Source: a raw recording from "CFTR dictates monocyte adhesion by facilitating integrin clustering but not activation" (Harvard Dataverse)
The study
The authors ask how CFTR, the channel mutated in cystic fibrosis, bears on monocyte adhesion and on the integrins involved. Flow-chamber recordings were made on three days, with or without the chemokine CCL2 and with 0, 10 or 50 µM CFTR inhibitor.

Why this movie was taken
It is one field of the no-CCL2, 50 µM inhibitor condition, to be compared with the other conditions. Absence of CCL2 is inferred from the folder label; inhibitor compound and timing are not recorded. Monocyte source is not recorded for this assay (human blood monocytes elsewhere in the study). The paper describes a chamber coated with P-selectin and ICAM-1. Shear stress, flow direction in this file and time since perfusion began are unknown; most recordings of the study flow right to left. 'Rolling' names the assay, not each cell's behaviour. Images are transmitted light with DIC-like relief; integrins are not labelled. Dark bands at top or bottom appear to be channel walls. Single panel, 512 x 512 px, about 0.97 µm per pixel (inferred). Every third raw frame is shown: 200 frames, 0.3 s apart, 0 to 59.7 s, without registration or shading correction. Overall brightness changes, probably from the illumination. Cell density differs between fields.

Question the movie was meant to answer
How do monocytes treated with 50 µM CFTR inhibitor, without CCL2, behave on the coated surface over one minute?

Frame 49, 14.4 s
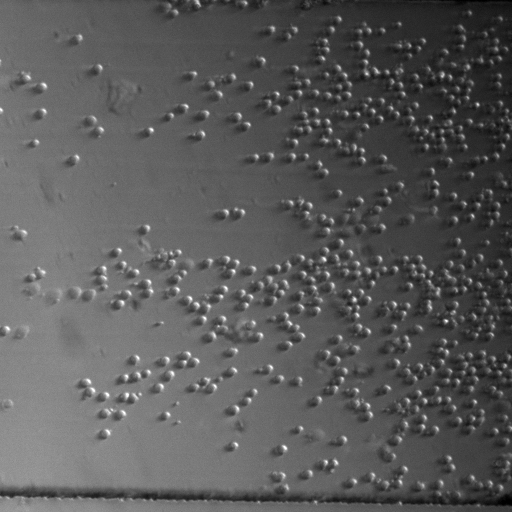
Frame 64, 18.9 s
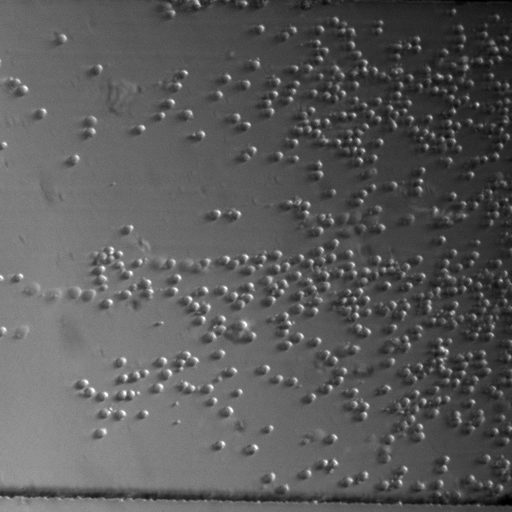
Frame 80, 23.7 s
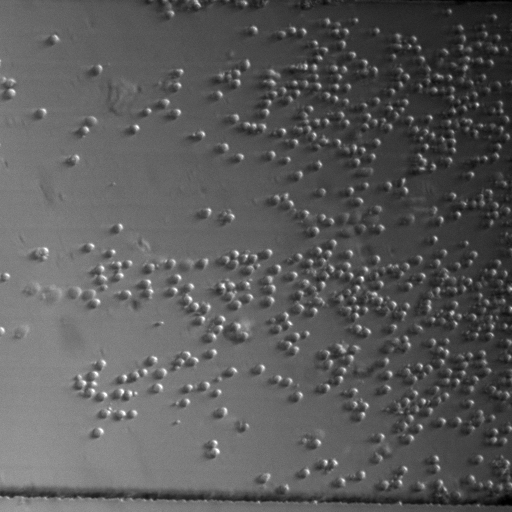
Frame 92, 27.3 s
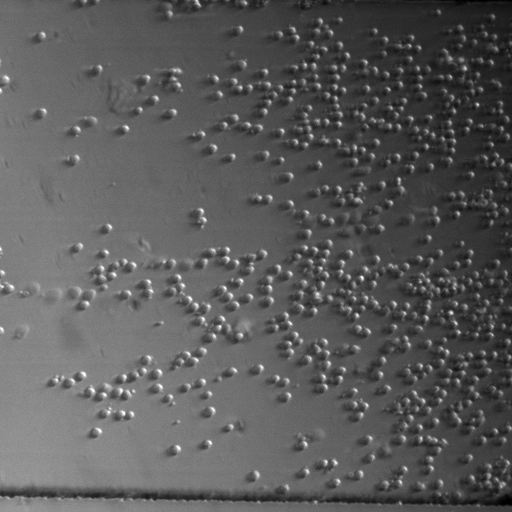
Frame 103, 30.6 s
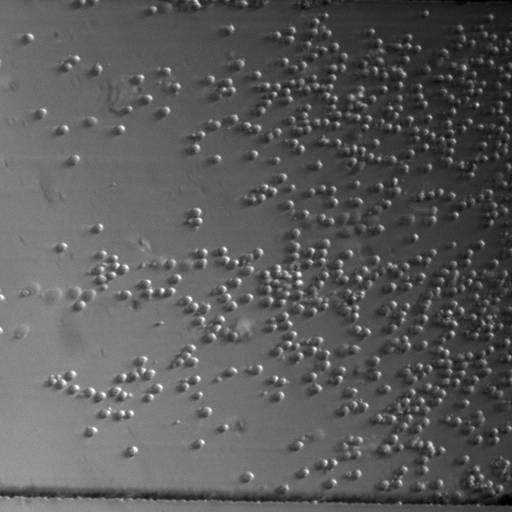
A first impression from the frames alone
Held monocytes flatten in place within a minute without added CCL2 and under 50 µM CFTR inhibitor. Seen: three monocytes that were round and high-relief at the start keep their positions while losing relief and looking broader. One starts at about 12-18 s and another at about 27 s; the third is slower. By the notes' estimates, losses run from about 30% to about half. A neighbouring holder and the wall marks stay sharp, so defocus is unlikely. Established: rolling on selectin alone normally keeps leukocytes round, and spreading usually needs integrin engagement and cytoskeletal remodelling. Inference: selectin or mechanical signalling, or basal β2 activity, may be enough in a minority. The staggered onsets look like a cell-by-cell switch rather than a field-wide change. Any CFTR effect is untested here.

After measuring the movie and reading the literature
A few stuck monocytes flatten within a minute
In one recording without added chemokine, three of six isolated white blood cells that stayed put lost height and broadened over a minute, two clearly and one weakly, while cells moving past them kept their shape; the cause, and any effect of the drug, could not be tested.

The decisive tests cannot be run on these files: nothing images the contact area, integrins or viability, the focus was not changed, and too few cells are held elsewhere. What follows concerns shape only.

A few monocytes in this field stop and stay. Of six isolated, initially round holders that could be measured, two lose relief strongly, 38% and 33%, and a third about 20%, though only 8% in its clean early frames; the other three lose 3-8%. In the clearest cell the reconstructed peak drops from 0.66 to 0.36 while half-height area rises 55%. Enlarged, one becomes an asymmetric oval and the others flatter discs.

Not everything agrees. Outlines grow only 5-10%. Integrated optical thickness is kept in two cells but falls 24% in the oval one, in a last window disturbed by neighbours. Blur would also conserve that quantity, so it argues against leakage of contents, not against lifting out of focus. The declines are gradual: fitted breaks near 20, 17 and 1.5 s do not establish a cell-by-cell switch, and one cell is hidden from about 12 to 27 s.

A field-wide artefact is unlikely. Isolated movers change by 3%, a wall mark is constant, the wall moves no more than 0.2 px and dimming comes only at the end. Measurements used single frames after division by local background; only the pictures average a few frames. Showing every third frame cannot create a slow one-minute trend. Transmitted light in one plane, however, gives relief, not height, so local defocus or swelling remains possible.

Does it repeat? Not in five other movies. The four without CCL2 gave about three clear round holders, none flattening: too few. With CCL2 and 50 uM inhibitor, none of 16 held tracks loses relief, some already flat at the first frame. Those may have spread earlier, but the count speaks against a general rule. Nothing here tests CFTR.

Early spreading of some arrested cells is the best reading. Nearest in print, PMC9692129 shows beta2 integrin extension within 30 s to minutes in neutrophils on P-selectin and ICAM-1 under flow without chemokine; PMC5291781 shows calcium bursts and PMC6279920 reviews shape change after arrest. Because the chamber is described as carrying ICAM-1, the first reader's premise of selectin alone does not apply. Left as new is the shape course of three monocytes. The source paper could not be opened; its record and abstract do not mention this.

The finding is small and expected in kind. A useful test would follow held cells by interference reflection with a beta2-blocking antibody and a viability dye, blind across inhibitor doses.

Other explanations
1) Field-wide defocus or illumination change: for, late dimming and a small decline in all six holders (3-8% in the stable ones); against, wall mark constant, movers -3%, wall stationary, effect precedes dimming. It could add a few percent but not 33-38%. About 0.03.
2) Local defocus, a held cell lifting or tilting: for, relief is lost with little outline growth, and blur also conserves the first moment, so conservation does not exclude it; against, rims remain defined, A becomes an asymmetric oval. About 0.10.
3) Swelling, lysis or death, including toxicity at 50 uM: for, ghost-like discs nearby, G fades, A's integrated thickness falls in its last window; against, B and C keep theirs. Swelling without leakage is not excluded. About 0.12.
4) Passive viscous flattening by drag, without signalling: gradual and unequal rates fit; not separable here.
5) Spreading on bare or damaged substrate, or of pre-activated or contaminating leukocytes: few cells in one field fit; not separable here.

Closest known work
Nearest opened: PMC9692129 (keyword passages): human neutrophils on P-selectin with or without ICAM-1, no chemokine, under flow; beta2 integrins extend over the cell on a >=30 s to minute timescale, force-dependent, enhanced by ICAM-1. Same: substrate pair, flow, no chemokine, timescale. Differs: neutrophils, integrin reporters and not shape, no CFTR inhibitor. Left as new: the shape course of three monocytes in one inhibitor-treated field.
PMC5291781 (opened): neutrophils firmly adhered on P-selectin without chemokine show force-triggered calcium bursts after about 75-100 s. Differs: neutrophils, calcium and not shape; that delay is longer than this movie, though time since arrest is unknown here.
PMC6279920 (opened, review): selectin outside-in signalling activates beta2 integrins, calcium and F-actin; arrest and calcium precede shape change within minutes. Differs: neutrophils, chemokine often present.
PMC3849276 (abstract only): PSGL-1 ligation raises beta2-dependent HL-60 adhesion to ICAM-1. Differs: cell line, antibody ligation.
PMC13685610 (opened): same group; outside-in signalling changes leukocyte shape and drives spreading. Differs: cytochalasin D and CCL2.
None found shows monocyte flattening with CFTR inhibitor.

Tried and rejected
Absolute-contrast outline area was nearly insensitive (B 194 to 204 px), a measurement against strong broadening; half-height area was used in addition. The reconstruction's 'volume' column had a drifting zero and the wrong sign and was not used; the direct first moment was. That script stopped at an already flat crowded cell (90,294), which had no uncontaminated frames. A track with an 85% 'loss' at (166,220) was set aside: its last relief (0.08) is close to bare background (0.05), so the tracker probably passed from a cell to the substrate. In the relaxed screen of other movies, ratios 0.13-0.5 were mostly cells passing over substrate marks; intermediate ratios (0.56-0.82, e.g. 132,82; 246,189; 193,163; 222,218) were dismissed by eye from small strips and not measured further. The first combined analysis returned no output and was rerun in parts. Searches for 50 uM inhibitor toxicity and for monocyte spreading time courses found nothing directly usable.

